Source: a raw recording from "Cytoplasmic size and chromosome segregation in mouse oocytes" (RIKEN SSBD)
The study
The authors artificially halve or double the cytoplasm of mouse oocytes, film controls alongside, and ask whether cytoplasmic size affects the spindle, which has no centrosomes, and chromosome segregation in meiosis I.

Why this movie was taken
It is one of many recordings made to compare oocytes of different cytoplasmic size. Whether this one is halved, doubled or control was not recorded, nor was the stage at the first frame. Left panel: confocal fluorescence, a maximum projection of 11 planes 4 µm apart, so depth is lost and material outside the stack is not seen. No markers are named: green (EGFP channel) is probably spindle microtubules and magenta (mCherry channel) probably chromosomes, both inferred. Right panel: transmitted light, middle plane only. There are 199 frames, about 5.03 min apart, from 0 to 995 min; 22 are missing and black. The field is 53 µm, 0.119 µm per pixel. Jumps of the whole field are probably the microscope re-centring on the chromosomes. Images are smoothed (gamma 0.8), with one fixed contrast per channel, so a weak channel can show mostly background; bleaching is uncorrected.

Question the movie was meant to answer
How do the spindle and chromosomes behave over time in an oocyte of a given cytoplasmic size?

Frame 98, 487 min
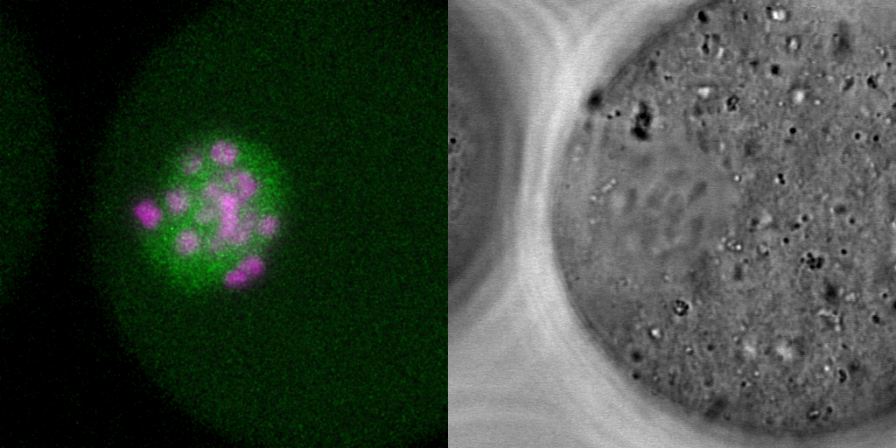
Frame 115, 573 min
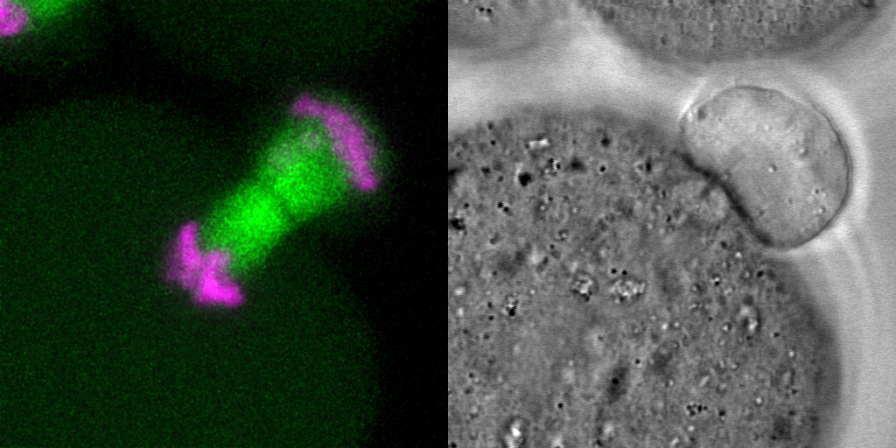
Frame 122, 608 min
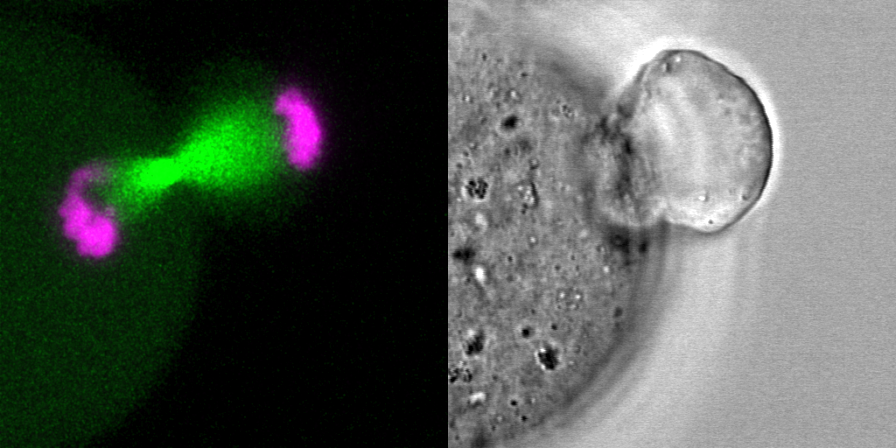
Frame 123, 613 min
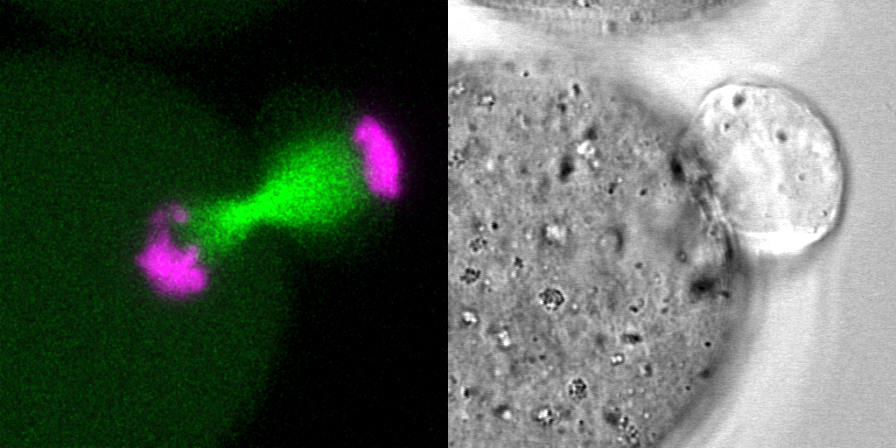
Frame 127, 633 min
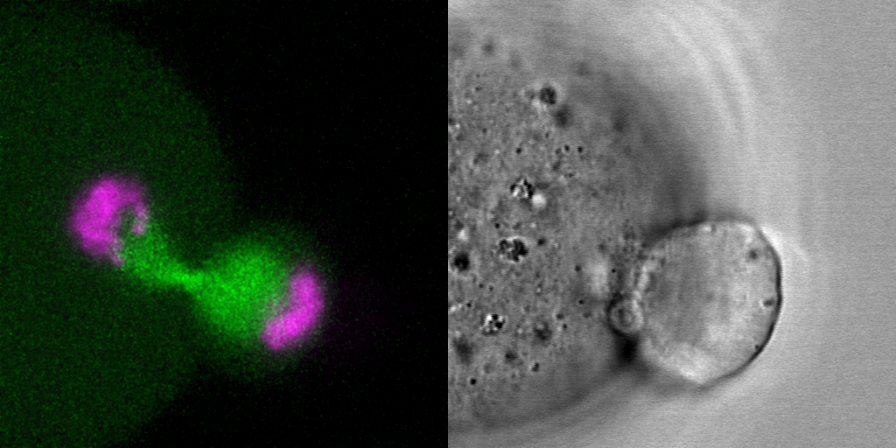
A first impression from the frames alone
A chromosome beyond a spindle pole returns shortly before anaphase, which then shows lagging chromatin. Seen: from 478 min one body lies about 10 µm from the chromosome band. At 508 min it sits outside the probable microtubule outline. It is no longer separate at 533 min, two sets are visible at 563 min, and one body lies midway at 568 min. Known: the mouse oocyte checkpoint can tolerate a few misaligned chromosomes, so a wait until congression would be informative. Inference: a late-congressing bivalent may have entered anaphase with uncorrected attachments. That it is the lagging body is a guess.

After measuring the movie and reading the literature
Stray chromosome rejoins late, then chromatin lags
In one small mouse egg cell a chromosome that had strayed to the end of the division spindle rejoined the others about 20–40 minutes before they separated, and one or two pieces then lagged briefly before catching up, but the film cannot show that these were the same chromosome.

Two tests that would decide the matter cannot be run. The returning chromosome cannot be followed into anaphase, because frames 106 and 112 are black and depth is lost, and no kinetochore or checkpoint marker was imaged. What follows is one event in one oocyte.

A chromosome-sized body lay at the spindle edge in 9 of 9 readable frames from 477 to 523 min, its centroid up to 2 µm outside the probable microtubule outline. It was level with the pole only at 508–518 min, not clearly beyond it. It then returned: 10.9, 10.3 and 8.3 µm from the plate at 513, 518 and 523 min, and nothing further out than 3.0 µm at 533 min. Projection could hide when this began, since the spindle was nearly end-on at 462–467 min. It does not explain the return: spindle length and width hardly changed and the plate stayed edge-on. Black frames prevent identification, and 5 min spacing limits timing.

Anaphase began between 553 and 563 min. The plate was still loose, with bodies 3.0–4.7 µm out until 553 min. One body lay midway between the sets at 568 min, then joined the polar-body set and was not separate at 603 min.

In 3 of 3 other movies a chromosome near a pole also returned, but earlier: about 230 min before anaphase in L2, 90 in L21 and 150 in L26. The same lag rule found no body near the midzone in 0 of 2 side-on anaphases. Two results weaken the contrast. L21 has small trailing bodies at one threshold, one at 0.76 of the distance when its sets are 23 µm apart, much like this oocyte at that separation. L2 had a body at 0.58 of the half-spindle some 15 min before an anaphase without midzone lag, so late misalignment need not give lag.

The cell is 56–57 µm wide against 69–71 µm for L2, about 0.53 of its volume, so it is probably a halved oocyte. By the abstract such cells align chromosomes more efficiently; one exception does not contradict an average.

The best account is late, incomplete alignment followed by a brief lag. Whether one caused the other is untested, and that both involve one chromosome is a minority possibility, about 0.2. The nearest paper opened, PMC7125192, already reports chromosomes off the plate 30 min before anaphase in 15–21% of control oocytes, with anaphase still occurring. All that is left as new is one timed example of return and transient lag. The source paper could not be read.

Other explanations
1. The laggard comes from another chromosome (second body at 508–523 min, or bodies 3–4.7 µm off the plate at 533–553 min). Several candidates; no track. About 0.6. 
2. Ordinary anaphase asynchrony, unrelated to alignment. For: resolved within about 40 min; L21 at 409 min also has small trailing bodies, one at 0.76 when its sets are 23 µm apart, close to 0.73–0.87 here at the same separation. Against: no body near 0.5 in L2 or L21. About 0.4 (overlaps with 1). 
3. The return is a tilt or depth effect. Against: stepwise approach, unchanged spindle size, plate edge-on. About 0.04. 
4. Debris rather than a chromosome. Against: size and brightness match and it rejoins. About 0.03. 
5. The checkpoint waited for this chromosome. For: timing in 1 event. Against: bodies 3.7–4.6 µm off the plate at 553 min did not hold anaphase. About 0.25, untestable.

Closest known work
Nearest, opened (passages): PMC7125192. Same: live mouse oocytes, chromosomes off the plate 30 min before anaphase I in 15% and 21% of controls (48% and 61% in extra-soft oocytes), anaphase still occurring, aberrant segregation. Differs: cortical tension was altered and no return shortly before anaphase is described in those passages. Left as new: only one timed example of return followed by transient lag. 
PMC3220673 (opened, passages): few kinetochores can hold the checkpoint in oocyte fractions; discusses cell size and asynchronous congression with routine attachment correction. Differs: micromanipulated fractions. 
PMC3898714 (opened, passages): says the meiosis I checkpoint responds weakly to a few misaligned chromosomes. Differs: cohesin genetics. 
PMC6680117 (abstract only): merotelic attachments and rare, mostly resolved laggards, in meiosis II. 
PMC7253481 (keyword passages only): spindle bipolarization, not this event.

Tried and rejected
Tilt as the cause of the return: rejected. 
Total red signal (55–61 before, 58–65 after) as proof of return: uninformative for one chromosome in a maximum projection. 
Tracking the polar body into the laggard: impossible across black frames 106 and 112. 
Rigid cell roll about the vertical image axis as the cause of spindle relocation: unlikely, as the spindle would turn end-on. 
Cell sizes of L21 and L26: circle fits unstable (53–85 µm), not used. Fits of the main cell at 548–573 min are also poorer (26 of call), so late spindle positions are approximate. 
My earlier statement that the others returned 95–270 min before anaphase was wrong: the larger figure timed the excursion, not the return; corrected to about 90–230 min. 
Absence of lag in L21 is weaker than first stated: two small trailing bodies at one threshold.

